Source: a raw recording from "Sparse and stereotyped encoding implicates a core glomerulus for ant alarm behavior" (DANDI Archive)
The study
The authors image odour-evoked calcium in the antennal lobe, the brain's first smell centre, of living clonal raider ants (Ooceraea biroi), and ask how alarm pheromones are represented across glomeruli and how alike this is between individuals. Alarm pheromones, general odorants and paraffin oil (negative control) were given.

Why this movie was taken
It is one of many recordings in the unilateral alarm pheromone set, not chosen for what it shows. A worker aged 98-104 days, with GCaMP6s in olfactory sensory neurons (ObirOrco-QF2, 15xQUAS-GCaMP6s; also ie1-DsRed), receives 0.75% 4-methyl-3-hexanol from 2.3 to 7.3 s. Two-photon imaging of the right lobe; up is lateral, right is anterior, though the picture may be rotated or mirrored. Left: fluorescence, brighter with more calcium, dim planes brightened. Right: largest dF/F among planes against the first two volumes, black 0% or less to white +150%; falls are not shown. Maximum projection of 8 of 33 planes, 15 µm apart, 35-140 µm deep, so depth is lost. 40 volumes, about 1.2 s apart, 0 to 47.18 s; 0.385 µm per pixel. Sideways movement was corrected, but not depth drift or bleaching; movement can cause speckle, patches or bright edges at right.

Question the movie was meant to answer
Does fluorescence in the lobe change around the odour pulse, and if so where, when and for how long?

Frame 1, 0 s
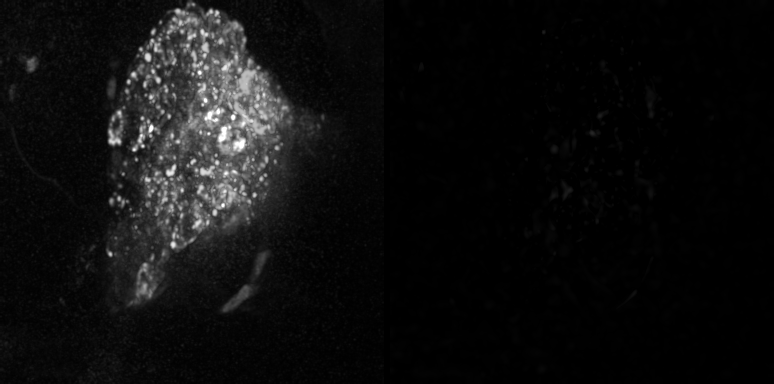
The antennal lobe is at rest, before the odour arrives, and we are looking at its sensory input. Olfactory sensory neurons in the antenna carry odorant receptors that work with the co-receptor Orco. Their axons run to the lobe, where, as known from insects generally, those sharing a receptor converge on the same glomerulus and pass their signal to projection neurons and local interneurons. Only the Orco-positive sensory neurons carry GCaMP6s here, so a rise will mainly report calcium entering their axons and terminals as spikes arrive, not the output of the lobe. Clonal raider ants have roughly 500 glomeruli, of which only a few answer the alarm pheromones tested in other work [PMC11265976], and the experiment asks which of them 4-methyl-3-hexanol, an alarm pheromone, recruits.

Resting GCaMP6s already outlines the lobe as a dense, tapering mass of neuropil. The many bright puncta and few ring-like profiles are steady-state signal, so brightness alone does not mean firing. The puncta may be axonal swellings; age alone is a poor explanation, since total GCaMP6s signal in the lobe did not differ between young and older workers [PMC11265976]. Glomerular borders are hard to separate in a depth projection. The dF/F map is almost black, with faint scattered flecks and no glomerulus-sized patch. This volume is part of the baseline, so that near-zero change is expected and does not prove the neurons are silent.

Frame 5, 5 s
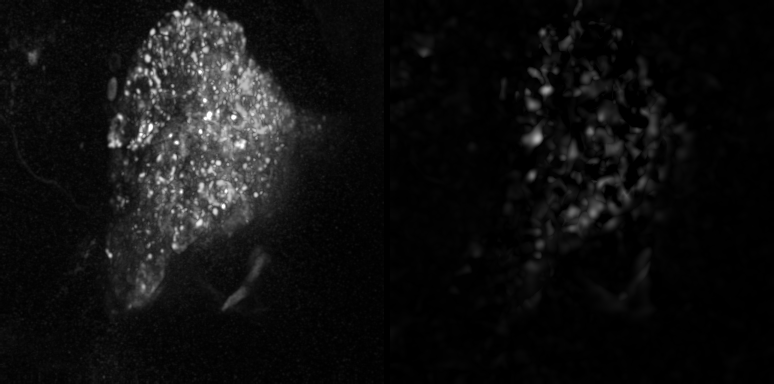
About 2.5 s into the alarm pheromone pulse, the lobe itself has probably shifted in depth, so this volume does not yet reveal which glomeruli the odour recruits. The bright ring of sensory-axon signal in the anterior half is already breaking up at 4 s and is mostly gone by 5 s, while another ring becomes visible nearer the medial side. Calcium could dim or brighten terminals, but would not readily swap such structures within a volume or two. The dF/F map agrees: small rises are scattered through most of the lobe, with dark gaps, and weaker ones fall on elongated structures outside it, where faint rises were present at 2 s too. The brain may have been displaced by muscle contraction or haemolymph pumping, but the cause is a guess, and a shift that begins almost as the odour valve opens need not be a reaction to the odour.

One posterior-edge cluster showed rises at 2 and 4 s, and one remains nearby. Sensory terminals there may be responding, but the rise moves by about 5 µm between those two volumes and changes shape, so a glomerular response remains unproven. A faint curved rise of about 20% also begins in the central lobe.

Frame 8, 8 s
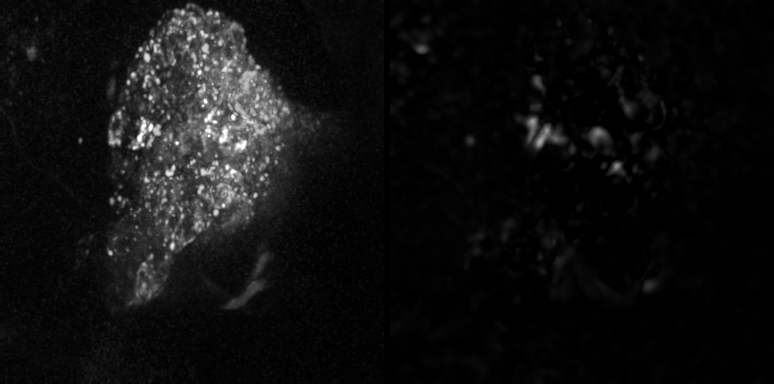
Sensory neurons now show a more convincing response to the alarm pheromone, confined to a few places in the lobe. Much of the widespread speckle, reduced at 6 s and back at 7 s, has gone by 8 s, so the lobe was probably moving back and forth in depth and has come closer to its baseline position. What remains is the elongated posterior-edge cluster, a central crescent and a small patch just anterior and medial to it. The crescent rises from about 20% at 5 s to 40-47% at 6-8 s, keeping its place through displaced and quieter volumes alike, and the raw signal there is about half again brighter than at rest. The small patch is newer, first detectable at 7 s.

The crescent is therefore the best evidence so far: axons carrying one or a few receptor types probably took up calcium during the pulse. The posterior rise also persists through all the volumes, but it keeps changing shape, so tissue movement explains it nearly as well. Signal outlasts odour offset at 7.3 s, as slow GCaMP6s decay or lingering odour would allow. Weak rises outside the lobe show that some movement remains, and the projection cannot tell whether each patch is one glomerulus.

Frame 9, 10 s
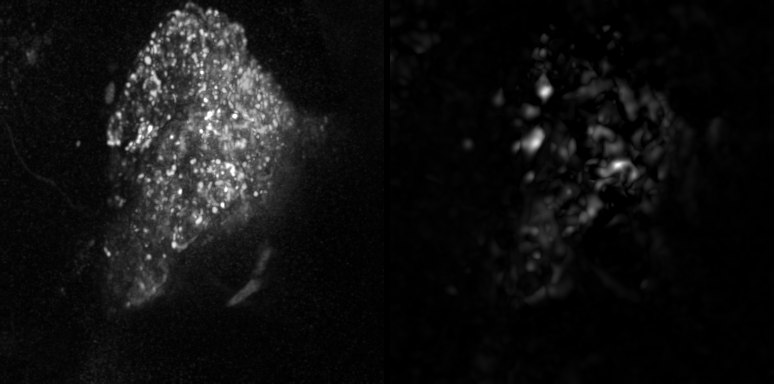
Sensory axons in the anterior-medial lobe have probably gained calcium, though the lobe has shifted in depth again about 2.4 s after the alarm pheromone ended. The small patch anterior and medial to the crescent, first detectable at 7 s, has doubled since 8 s to a mean rise of about 80% and is now a bright arc, with matching bright profiles in the raw signal. Its place has not changed. In another recording of this ant with the same odour, the strongest rise lies at nearly the same place and also builds up over these seconds, so an odour response is likely there, although displacement may shape and strengthen the arc.

Elsewhere the bright posterior puncta in the raw signal dim and rearrange between 8 and 10 s, an outline appears beside the posterior edge, and the elongated structure outside the lobe changes shape. Weak rises again cover most of the neuropil in a broken pattern of streaks and gaps, as expected when terminals move in and out of the sampled planes. The posterior cluster has become one compact spot, with a brighter spot lateral to it that was almost absent at 8 s; both may owe as much to movement as to firing. The central crescent persists more faintly, consistent with slow GCaMP6s decay or lingering odour.

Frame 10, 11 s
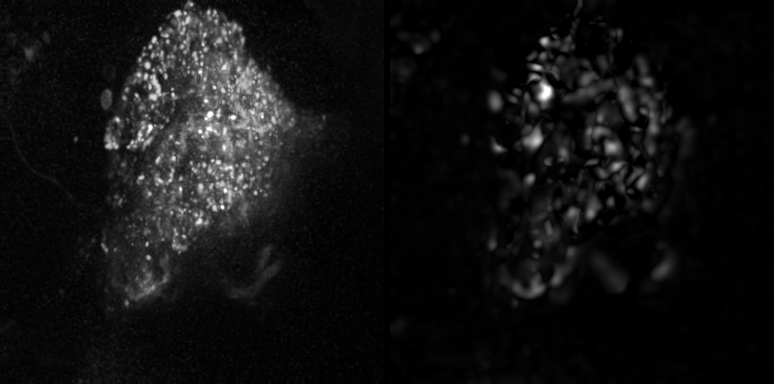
The lobe has probably moved further from its baseline depth, so movement now adds more to the map than the sensory axons' own calcium. About 4 s after odour offset, fragmented rises cover more of the neuropil and reach beyond it. The elongated structure outside the lobe becomes forked in the raw signal and gains dF/F along with its surroundings, which odour-driven input to glomeruli would not explain.

The anterior-medial arc breaks into smaller pieces, but its site keeps a mean rise of about 45%. So abrupt a drop from 80% points to terminals leaving the sampled planes rather than to calcium clearance, while the remaining rise fits axons still holding calcium. The crescent, at about 35%, has barely changed despite the larger displacement, which supports a real response there. The spot lateral to the posterior cluster intensifies as large bright profiles appear along that edge, so it may be terminals entering the sampled planes. The posterior cluster remains in place but dimmer, through decay or displacement.

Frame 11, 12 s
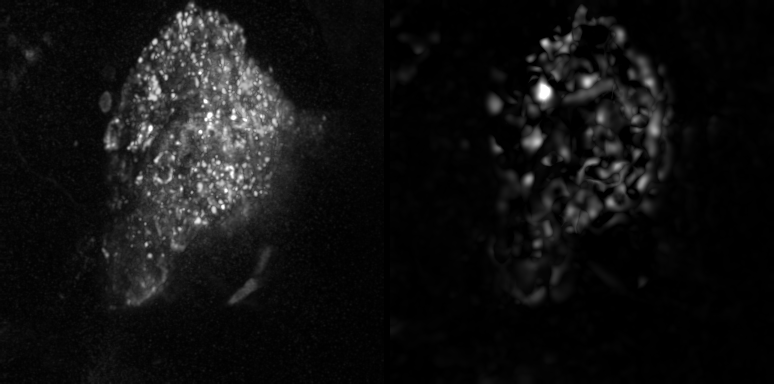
Sensory axons at the central crescent are probably clearing calcium, about 5 s after the pheromone ended: the rise there halves between 11 and 12 s, from about 35 to 16%, although the lobe is still displaced. The shift is not uniform. Outside the lobe, the forked structure returns to a single slender profile and its dF/F largely vanishes, so that region has probably come back towards its baseline planes. Inside, ring-like profiles appear in the medial half of the raw signal, the speckle rearranges, and a chain of rises sharpens along the anterior border. An edge-following band is more likely to be a shifted boundary than newly recruited axons, and the same rearrangement could have hastened the crescent's fading.

The anterior-medial site keeps a rise of about 50% within the speckle, so its axons may still hold calcium. The spot lateral to the posterior cluster holds its place and remains the strongest rise, while the cluster keeps nearly the same shape and brightness. Lasting calcium in those terminals is possible, but a spot that strengthened after odour offset, together with the displacement, does not look like simple GCaMP6s decay. The cluster's near-steady level weakens the decay reading of its dimming at 11 s.

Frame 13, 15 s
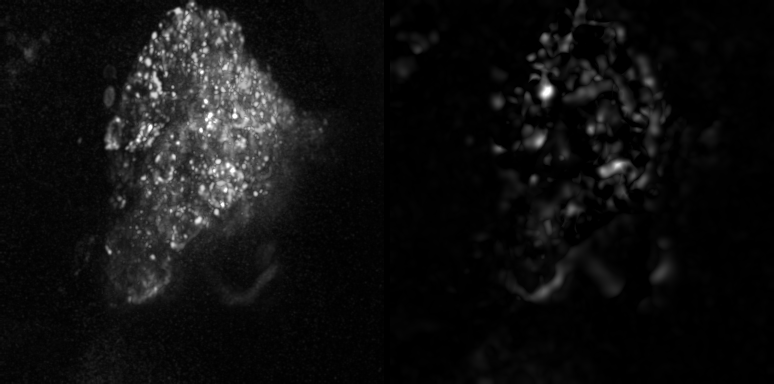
The lobe holds nearly still until 13 s, then moves again by 15 s, about 7 s after the pheromone ended. From 12 to 13 s both the raw signal and the dF/F pattern barely change, so the speckle at 12 s came from a held displacement rather than continuous jitter. By 15 s the ring-like profiles in the medial half are replaced by other puncta, and the structure outside the lobe bends and dims. Rises return around that structure and along the medial tip, while those through the medial neuropil and anterior border weaken, so parts of the brain have probably moved closer to baseline and others further away.

As the speckle thins, the anterior-medial rise stands out again as a short band, at the place of the patch of 8 s and the arc of 10 s. It never left: its mean rise stayed near 50% through 12-13 s and is now about 70%. The recovery to a clear band probably reflects terminals returning to the sampled planes, and the persistence suggests that their axons have held calcium since the pulse. The posterior cluster and the spot lateral to it stay in place, the spot now smaller. Lasting calcium is possible there too, but decay cannot be separated from movement.

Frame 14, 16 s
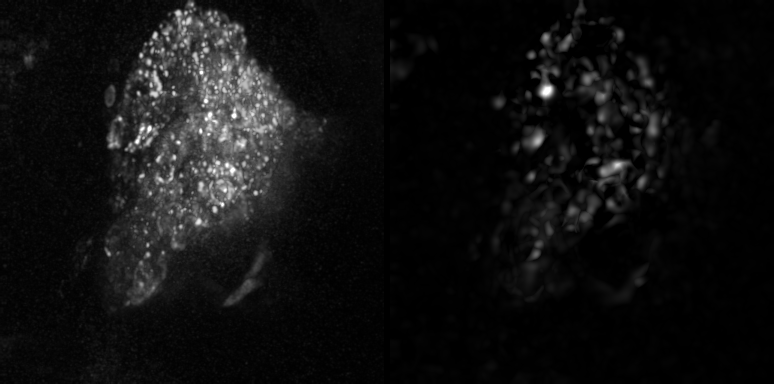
The medial end of the lobe moves again about 8 s after the pheromone ended, while the posterior-lateral part stays comparatively still, so the brain is probably deforming or tilting rather than shifting as one block. At the medial tip the bright rim gives way to ring-like outlines, and the slender structure outside the lobe becomes pronged. The dF/F band along that tip and the rises around the structure mostly vanish, while small new fragments appear in the medial neuropil. Calcium clearance alone would not lower one set of rises and create another beside it within one volume.

The posterior cluster, the spot lateral to it and the anterior-medial band all keep nearly the same place and strength. Bright puncta around the first two barely rearrange, so a held displacement would also look steady there. The anterior-medial band is a stronger case for lasting calcium, because it has kept its place since 8 s through several different displacements. Its rise of about 70%, more than 8 s after the odour, is longer than brief firing would leave and suggests lingering odour or prolonged firing.

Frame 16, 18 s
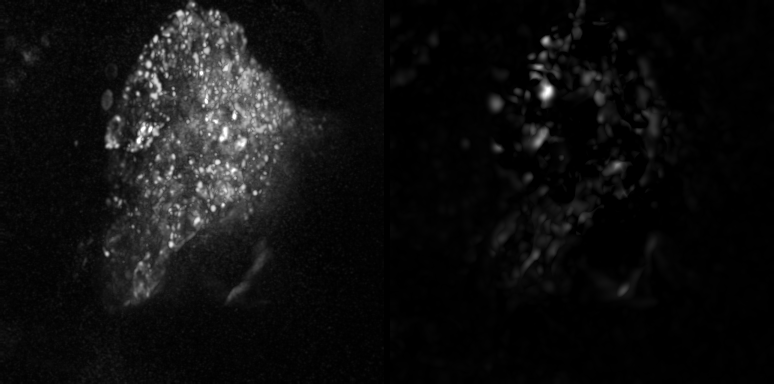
The central and anterior lobe has probably come back towards its baseline depth almost 11 s after the pheromone ended, taking much of the false signal with it. Large bright profiles reappear there in the raw fluorescence at 18 s without a matching dF/F rise, as expected if those axon swellings were already bright during baseline. The surrounding speckle thins. At the medial tip and outside the lobe, rises appear at 17 s and mostly vanish by 18 s, too briefly and too widely to be odour input.

The anterior-medial band shrinks and dims over three volumes, from about 70 to 55 and then 37%. That gradual fall fits sensory axons clearing calcium, although returning tissue may speed it. The posterior cluster narrows only slightly, and the spot lateral to it stays strong. Their sensory axons may still hold calcium, but nearby puncta rearrange, streaks appear lateral to the spot and another posterior-edge patch brightens, so this part is probably still displaced and lasting calcium remains unproven.

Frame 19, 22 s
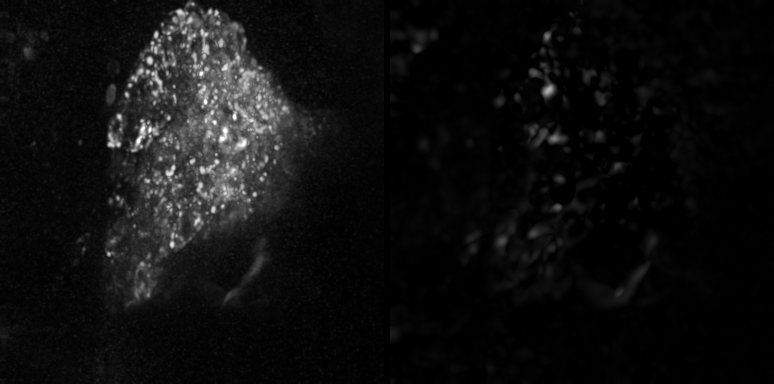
The lobe is probably settling closer to its baseline depth, almost 15 s after the pheromone ended, though not evenly. Speckle thins through the anterior and lateral neuropil, while rises gather at the posterior-medial edge by 19 s and then weaken. There, faint puncta come into view just outside the lobe and the slender structure beyond it keeps changing shape, so that end is still moving.

The anterior-medial band has faded to a faint streak, with a mean rise of 13-20% from 19 s, so the sensory axons there have probably cleared most of their calcium some 12-15 s after the odour. The posterior cluster breaks into streaks beside a separate patch within one volume at 19 s, which calcium clearance would not do, so part of its signal is displaced axon terminals. The spot lateral to it deforms at 19 s, becomes compact again by 21 s and is clearly dimmer by 22 s. Sensory axons there may be clearing calcium, but the surrounding false signal fades too, so returning tissue explains the decline as well.

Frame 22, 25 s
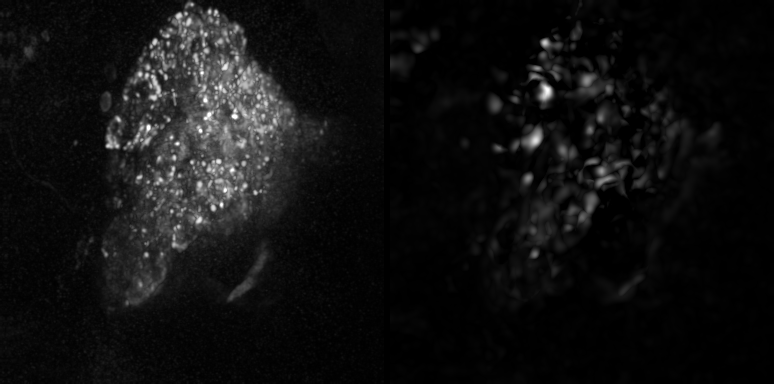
The lobe has probably left its baseline depth again, about 18 s after the pheromone ended, so the settling seen at 22 s was temporary. At 23 s the speckle briefly thins in the medial neuropil, but by 24 s rises form pointed, star-like shapes around dark gaps in the central lobe. By 25 s these are replaced by curved fragments and patches through much of the neuropil, with faint rises beyond the anterior edge, while raw puncta rearrange in the medial half. Such quick replacement suits terminals crossing the sampled planes, not sensory axons answering an odour long gone. The anterior-medial site also flickers back to about 30% at 23 s and halves by 24 s, so displacement adds some signal there as well.

The spot lateral to the posterior cluster stretches at 23 s and is compact and bright again by 25 s, when the cluster also gathers into one strong patch. Their return weakens calcium clearance as the reason for the dimming at 22 s, since a decaying response should not recover. Spontaneous firing could rebrighten these axons, but the simultaneous speckle favours displacement.

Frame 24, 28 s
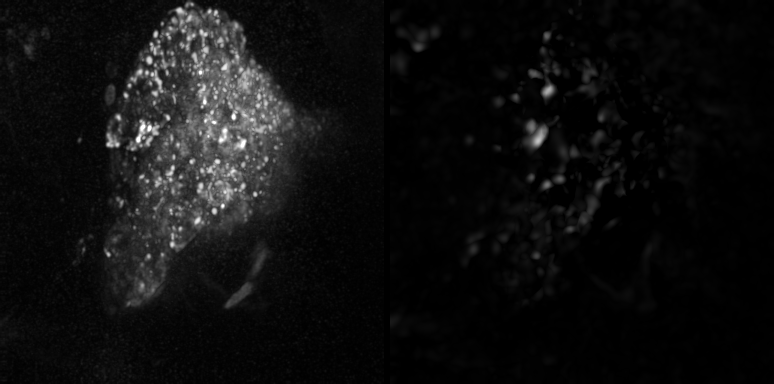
The lobe has probably swung back towards its baseline depth, about 20 s after the pheromone ended. Much of the speckle holds through 27 s, while rises flare around the medial tip and the slender structure outside the lobe. By 28 s those flares have largely gone and the speckle thins sharply across the neuropil. Large bright profiles reappear in the anterior lobe with almost no dF/F, as at 18 s, so these axon swellings were probably already bright at baseline.

The two posterior sites now part ways. The lateral spot shrinks and dims with the speckle, so its rebrightening at 25 s was probably mostly movement. The posterior cluster stays strong and becomes the brightest rise. Its sensory axons may still hold calcium or sense lingering odour, since GCaMP6s decay alone should be over by now. But the cluster splits into two parts as raw puncta there brighten and rearrange, so local displacement remains at least as likely.

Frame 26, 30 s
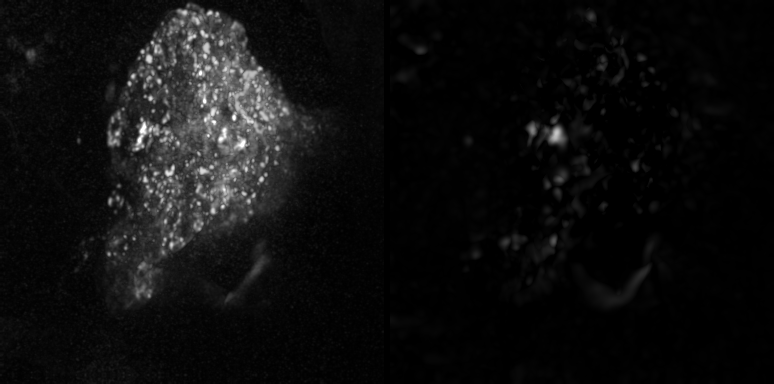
The lobe comes nearer its baseline depth at 29 s than at any time since 8 s, almost 22 s after the pheromone ended, then moves off again by 30 s. At 29 s nearly all the speckle vanishes, although falls are not shown, so terminals that dimmed or left the planes would also look dark. The anterior-medial site and the central crescent are nearly dark too, so calcium there has probably returned close to rest. By 30 s thin curved rises and small patches return through the neuropil, a ring-like outline appears at the medial tip, and dF/F spreads along the slender structure outside the lobe.

The spot lateral to the posterior cluster nearly disappears with the speckle and does not return, so any calcium rise there has ended or was never large. The posterior cluster survives the quiet volume at almost the strength it had at 8 s. An odour response should not stay undiminished for 20 s after a 5 s pulse, so this corner of the lobe has probably not returned to its baseline planes. Its rearrangement agrees: it gains an anterior part at 29 s that becomes a compact bright spot by 30 s as its former core fades, with raw puncta regrouping there.

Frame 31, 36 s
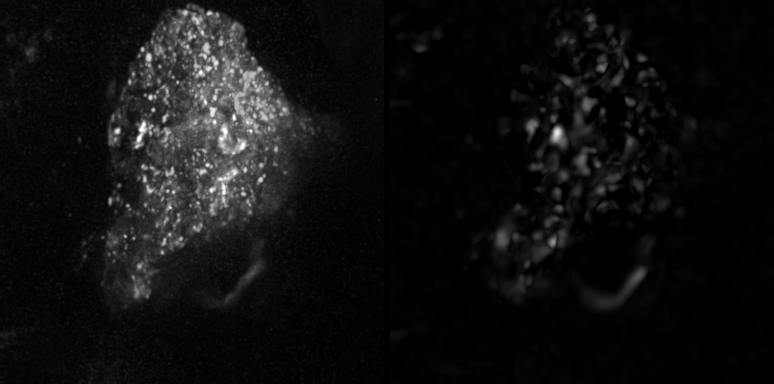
The lobe stays near its baseline depth until 33 s, then moves progressively away, almost 29 s after the pheromone ended. By 36 s fragmented rises fill most of the neuropil and the posterior-medial edge, while a ring-like profile stands out in the anterior-central raw signal. New input to so many glomeruli is unlikely this late. The slender structure outside the lobe has nearly the same curved shape at 31 and 36 s, despite very different speckle in the lobe, so the tissues are not moving as one block.

The posterior cluster switches between two forms. Its compact anterior spot gives way to streaks at 33 s and returns by 34 s in almost the same place. Calcium clearance cannot explain that return; renewed firing could, but terminals passing between two depths fit better. The streaks, however, persist in the quietest volume of this interval, so some lasting calcium in these sensory axons remains possible, though local displacement is not excluded.

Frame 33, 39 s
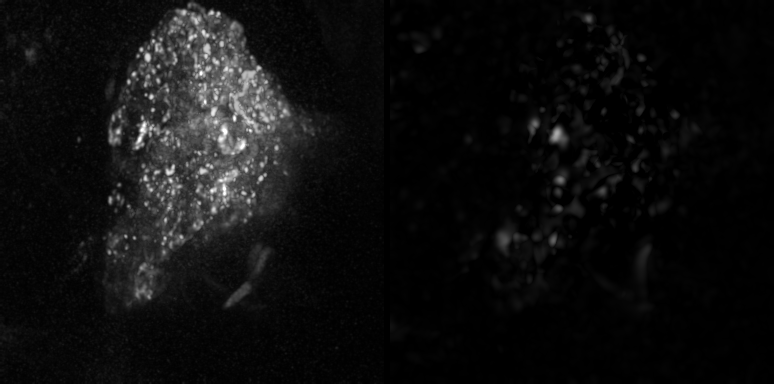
The lobe has probably moved partway back towards its baseline depth, almost 32 s after the pheromone ended. Much of the speckle holds through 38 s, then thins and weakens across the neuropil by 39 s. The anterior-central ring of axon signal breaks into streaks at 38 s and re-forms by 39 s with little dF/F of its own, as expected if those axons were already bright at baseline. Outside the lobe, the slender structure forks and most of its dF/F fades, so tissue there is still shifting too.

The posterior cluster's compact anterior spot outlasts the speckle, dimming slightly and spreading but staying in place, and a neighbour on its posterior side fades at 38 s and returns. This weakens the 36 s view that the compact form belongs to displaced volumes and the streaks to quiet ones. Extra calcium in its sensory axons cannot be excluded, but a patch at the posterior-medial edge persists as well, and in another recording of this ant a rise appears at about the same place before the odour. Incomplete return of the tissue is therefore more likely than a lasting odour response.

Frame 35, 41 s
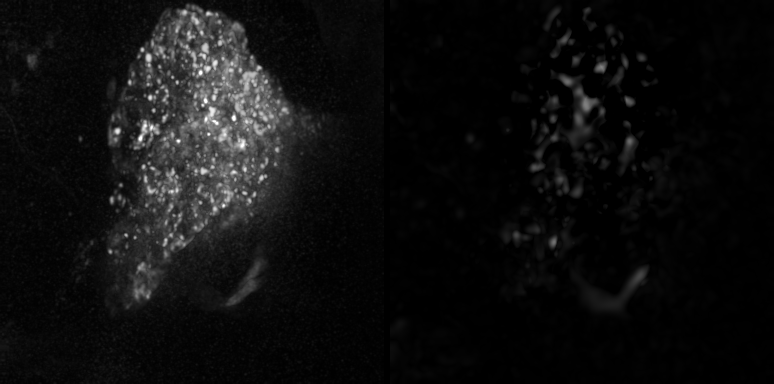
The lobe probably shifts to another displaced depth, almost 34 s after the pheromone ended, so the partial return at 39 s did not last. At 40 s fragmented rises spread through the neuropil while the anterior-central ring of axon signal is still visible; by 41 s the ring has given way to scattered puncta. Rises at the medial tip and posterior-medial edge weaken, yet dF/F along the slender structure outside the lobe strengthens into a curve, as expected if the tissues move unevenly.

The posterior cluster's compact anterior spot stays bright at 40 s, then almost vanishes by 41 s as raw puncta there rearrange. A calcium rise that had lasted many seconds should not clear so abruptly, so the spot was probably mostly displaced terminals, which weakens the case for lasting calcium. A branched central rise, already present at 36 and 38 s but dark at 39 s, returns at 40 s and persists. Spontaneous sensory firing could cause it, but it comes and goes with the speckle, which favours movement.

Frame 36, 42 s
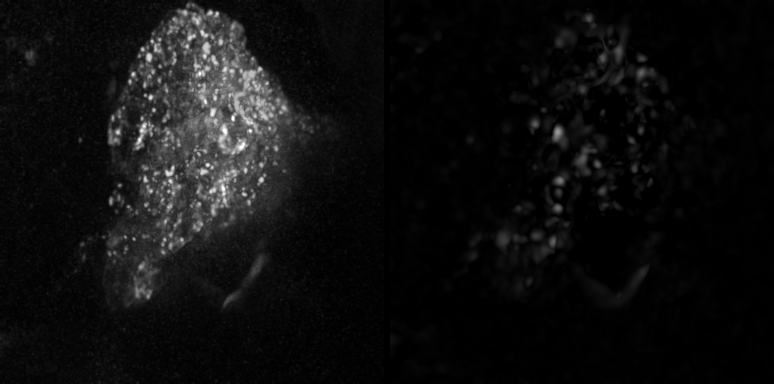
The lobe has probably swung partway back towards its baseline depth, almost 35 s after the pheromone ended, with the anterior-central part returning furthest. The ring of axon signal lost at 41 s is visible there again, with a second ring-like outline lateral to it, yet dF/F around them is mostly dark, as expected if those axons were already bright at baseline. Outside the lobe, the slender structure thins and its curved dF/F fades, while thin curved rises appear in the lateral neuropil, so the tissue is still moving unevenly.

The branched central rise breaks up within one volume, leaving a smaller patch at its medial end. Calcium clearance from spontaneous firing would probably be smoother, so displaced terminals remain the better explanation. Compact rises again line up through the posterior half of the lobe, as at 39-40 s, and the brightest is the posterior cluster's compact spot, back in the place it left at 41 s. Sensory axons there could be firing again, but a return to the same place together with the rings favours local displacement.

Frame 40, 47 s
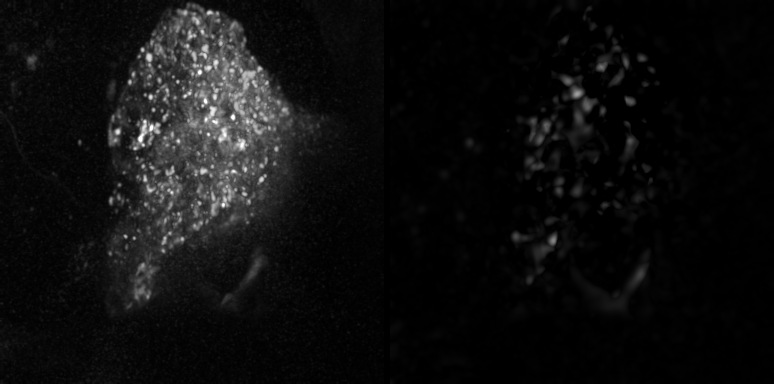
The lobe probably holds a displaced depth until 46 s, then shifts abruptly by 47 s, almost 40 s after the pheromone ended. Until then the anterior-central ring of axon signal stays in view and the bright rise near the posterior cluster keeps its place, so its persistence needs no renewed firing. By 47 s the ring breaks into puncta, that rise is replaced by one anterior-lateral to it, and the posterior cluster fragments as raw puncta brighten there. Rises along the lateral edge, present from 44 s, also vanish. The raw pattern is now most like that of 41 s, when the same central site was bright and the compact spot faint, so the lobe has probably returned to that depth; calcium clearance would not rearrange terminals in this way. The slender structure outside regains its 42 s shape although the lobe does not, so the tissues still move independently.

The recording therefore ends without a clean return to baseline. The anterior-medial rise, building from 7 s to a peak near 10 s and fading by about 20 s, is the best candidate for sensory axons responding to the alarm pheromone, and the central crescent of 5-11 s is the next best. The posterior cluster came and went with the tissue to the end, which makes it a weak candidate. Glomerular identity cannot be established.

